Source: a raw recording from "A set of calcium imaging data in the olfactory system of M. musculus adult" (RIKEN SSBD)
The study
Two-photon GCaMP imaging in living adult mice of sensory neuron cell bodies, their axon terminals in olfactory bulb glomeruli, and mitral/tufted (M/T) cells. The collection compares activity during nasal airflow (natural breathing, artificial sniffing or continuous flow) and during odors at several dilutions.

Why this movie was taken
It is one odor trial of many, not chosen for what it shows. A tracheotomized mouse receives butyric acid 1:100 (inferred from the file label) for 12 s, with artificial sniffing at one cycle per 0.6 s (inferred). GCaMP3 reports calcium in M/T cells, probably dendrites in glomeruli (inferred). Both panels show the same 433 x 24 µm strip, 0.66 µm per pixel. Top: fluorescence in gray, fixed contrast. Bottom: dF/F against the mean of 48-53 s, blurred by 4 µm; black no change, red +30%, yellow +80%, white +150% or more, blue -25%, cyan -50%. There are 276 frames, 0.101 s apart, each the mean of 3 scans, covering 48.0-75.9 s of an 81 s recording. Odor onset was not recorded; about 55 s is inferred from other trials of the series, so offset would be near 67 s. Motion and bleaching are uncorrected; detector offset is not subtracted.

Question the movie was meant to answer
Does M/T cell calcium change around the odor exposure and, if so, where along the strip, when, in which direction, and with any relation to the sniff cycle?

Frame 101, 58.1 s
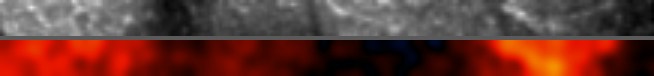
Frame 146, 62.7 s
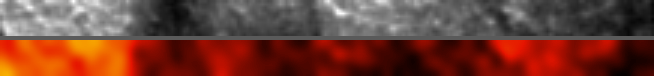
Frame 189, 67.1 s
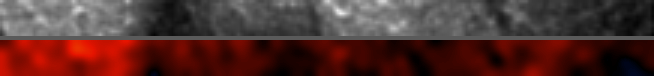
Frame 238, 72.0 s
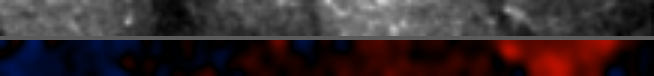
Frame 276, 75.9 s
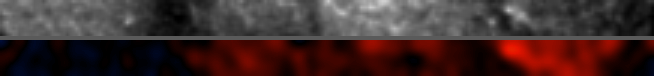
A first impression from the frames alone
A strongly odor-driven glomerulus falls silent, then regrows sniff-locked volleys to a steady level well above its pre-odor ripple. Seen: far-right calcium drains after the last odor volley and lies at or slightly below baseline at 67.9-68.7 s. By the notes' measurements, crests then grow sniff by sniff from 69.2 s (+6, +16, +21, +27%) to a plateau of about +25-29% that does not decay by 75.9 s. The airflow ripple continues in other patches during the silence, so sniffing did not stop. Known: odor can adapt sensory neurons and recruit glomerular inhibition, and airflow alone can drive the bulb. Inference: simple odor clearance should give shrinking volleys without a gap, so release from adaptation or inhibition onto an enhanced airflow response fits better. A steady trace of odor acting on recovering receptors could give the same gap and plateau. The notes report recurrence in three other trials, so chance is unlikely, but the cause is open.

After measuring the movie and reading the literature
Odor-driven glomerulus dips, then regrows sniff-locked pulses
In all four recordings of one mouse's olfactory bulb, after a 12-second butyric acid smell ends, one spot's calcium dips for about a second and then grows into sniff-by-sniff pulses larger than before the smell, for a reason these movies cannot settle.

What cannot be tested comes first. No odor record, air-only trial, sensory-terminal recording or purge after offset is available, so the cause stays open.

What is seen: after a 12 s butyric acid exposure, the right-hand glomerulus dips below every pre-odor window at about 68-69 s in 4 of 4 trials. Its mitral/tufted calcium then climbs sniff by sniff, in the main movie from 69.2 s to crests near +28% by 71 s, and shows no measurable decay by 75.9 s. All three other trials repeat this. They share one field, odor and dilution, so the claim extends to one glomerulus.

One word of the first reader's account fails. The glomerulus is not silent: a sniff ripple persists in the dip, clearly below its pre-odor range in only 2 of 4 trials. The left glomerulus is the one that nearly loses its ripple, in 4 of 4, and it does not overshoot.

Sniff phase separates the states. Against the middle patch, the right glomerulus is at +28 deg before odor, -63 deg in odor, and -3 to -17 deg late in the movie. Plateau and odor phases do not overlap in 4 of 4 trials; plateau and pre-odor phases overlap slightly in 2 of 4.

Residual odor acting on recovering receptors is my leading guess, at about 45%. This glomerulus leads the left one by 53-95 ms at onset and droops most during odor, in 4 of 4; acid glomeruli can be very sensitive. Against it, the plateau does not wash out, and it is not the old airflow ripple plus a scaled odor response: a fit needs 1.6-2.4 times the airflow ripple as well. Middle patches are also mildly raised. Enhanced response to odor-free airflow is nearly as likely (about 38%), and both may act.

Could processing produce it? Averaging three scans limits timing to 0.1 s, and slow GCaMP3 blunts each volley and could shift apparent phase when amplitude or shape changes, so phase is supporting evidence only. Offset left in the baseline scales dF/F and makes percentages approximate, but cannot create a dip followed by growth. The excerpt ends at 75.9 s of 81 s, so later decay would be missed. In-plane motion was excluded; focus was not measured.

The source paper could not be opened. The nearest opened paper, PMC6597857, reports small transients after odor from incomplete clearance. The dip followed by a sustained, phase-shifted plateau was not described in the passages read. I rate it a new case of a known kind.

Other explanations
1. Enhanced response to odor-free airflow after release from adaptation or inhibition (about 38%). For: flat plateau; the 1.6-2.4-fold airflow term; weaker rises in the middle and mid-left patches. Against: plateau phase is about 30-45 deg (50-75 ms) earlier than R's own airflow ripple, though window ranges overlap slightly in 2 of 4 trials; L, also strongly driven, does not overshoot. A mixture with residual odor is possible.
2. Lateral disinhibition of R by suppression of glomeruli such as L (about 10%). For: L is low while R is high. Against: L is low throughout while R first falls and then grows.
3. Motion, focus, bleaching or display artefact (under 3%): in-plane shift followed in a check, both panels agree; focus was not measured, but a focus change would not give a sniff-modulated rise confined mainly to one glomerulus in 4 of 4 trials.
4. Unrecorded second valve event near 69 s (about 4%): cannot be excluded; gradual growth argues against a step.

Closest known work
Nearest opened: PMC6597857 (passages), two-photon imaging of mitral/tufted cells and other bulb cells under artificial inhalation; small transients just after odor are attributed to incomplete clearance. Same: sniff-driven responses after offset, and the cause favoured here. Different: no described dip followed by growth to a sustained plateau. What is left as new is that time course, with the shifted sniff phase, in one glomerulus.
PMC3578271 (passages): OFF responses in 3% of responding juxtaglomerular cells and 2% of responding glomerular regions; described as transient.
PMC4585128 (passages): after 30 s of odor, M/T glomerular responses are reduced for minutes, attributed to sensory neuron adaptation. This counts against full recovery within about 3 s, though exposure was longer and tested with new pulses.
PMC8474650 (passages): adaptation arising within the bulb; also cites substantial sensory neuron recovery within 6 s.
PMC6397952 (passages): M/T cells preferring concentration decrements.
PMC5719977 (passages): mitral cell adaptation to background odor.
PMC9352350 (passages): very sensitive acid glomeruli; odorant adsorption treated as a risk.
PMC5890244, PMC11908152 (opened): no relevant post-offset passage found.
An odor-afterimage paper recalled from memory was not found.

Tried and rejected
- Complete silence of R in the gap: tested against 27 pre-odor windows and rejected (below all of them in only 2 of 4 trials).
- Plateau as unchanged airflow plus scaled odor response: does not fit.
- Motion as the cause: followed, effect unchanged.
- Carry-over between trials: no consistent pre-odor decline in R, similar gray baseline.
- Different tufts after offset: maps match; the right rim regains a larger share of its late-odor level (0.91 against 0.67-0.69), not pursued.
- Plateau wash-out: none over 72-76 s; 76-81 s is not in the file.

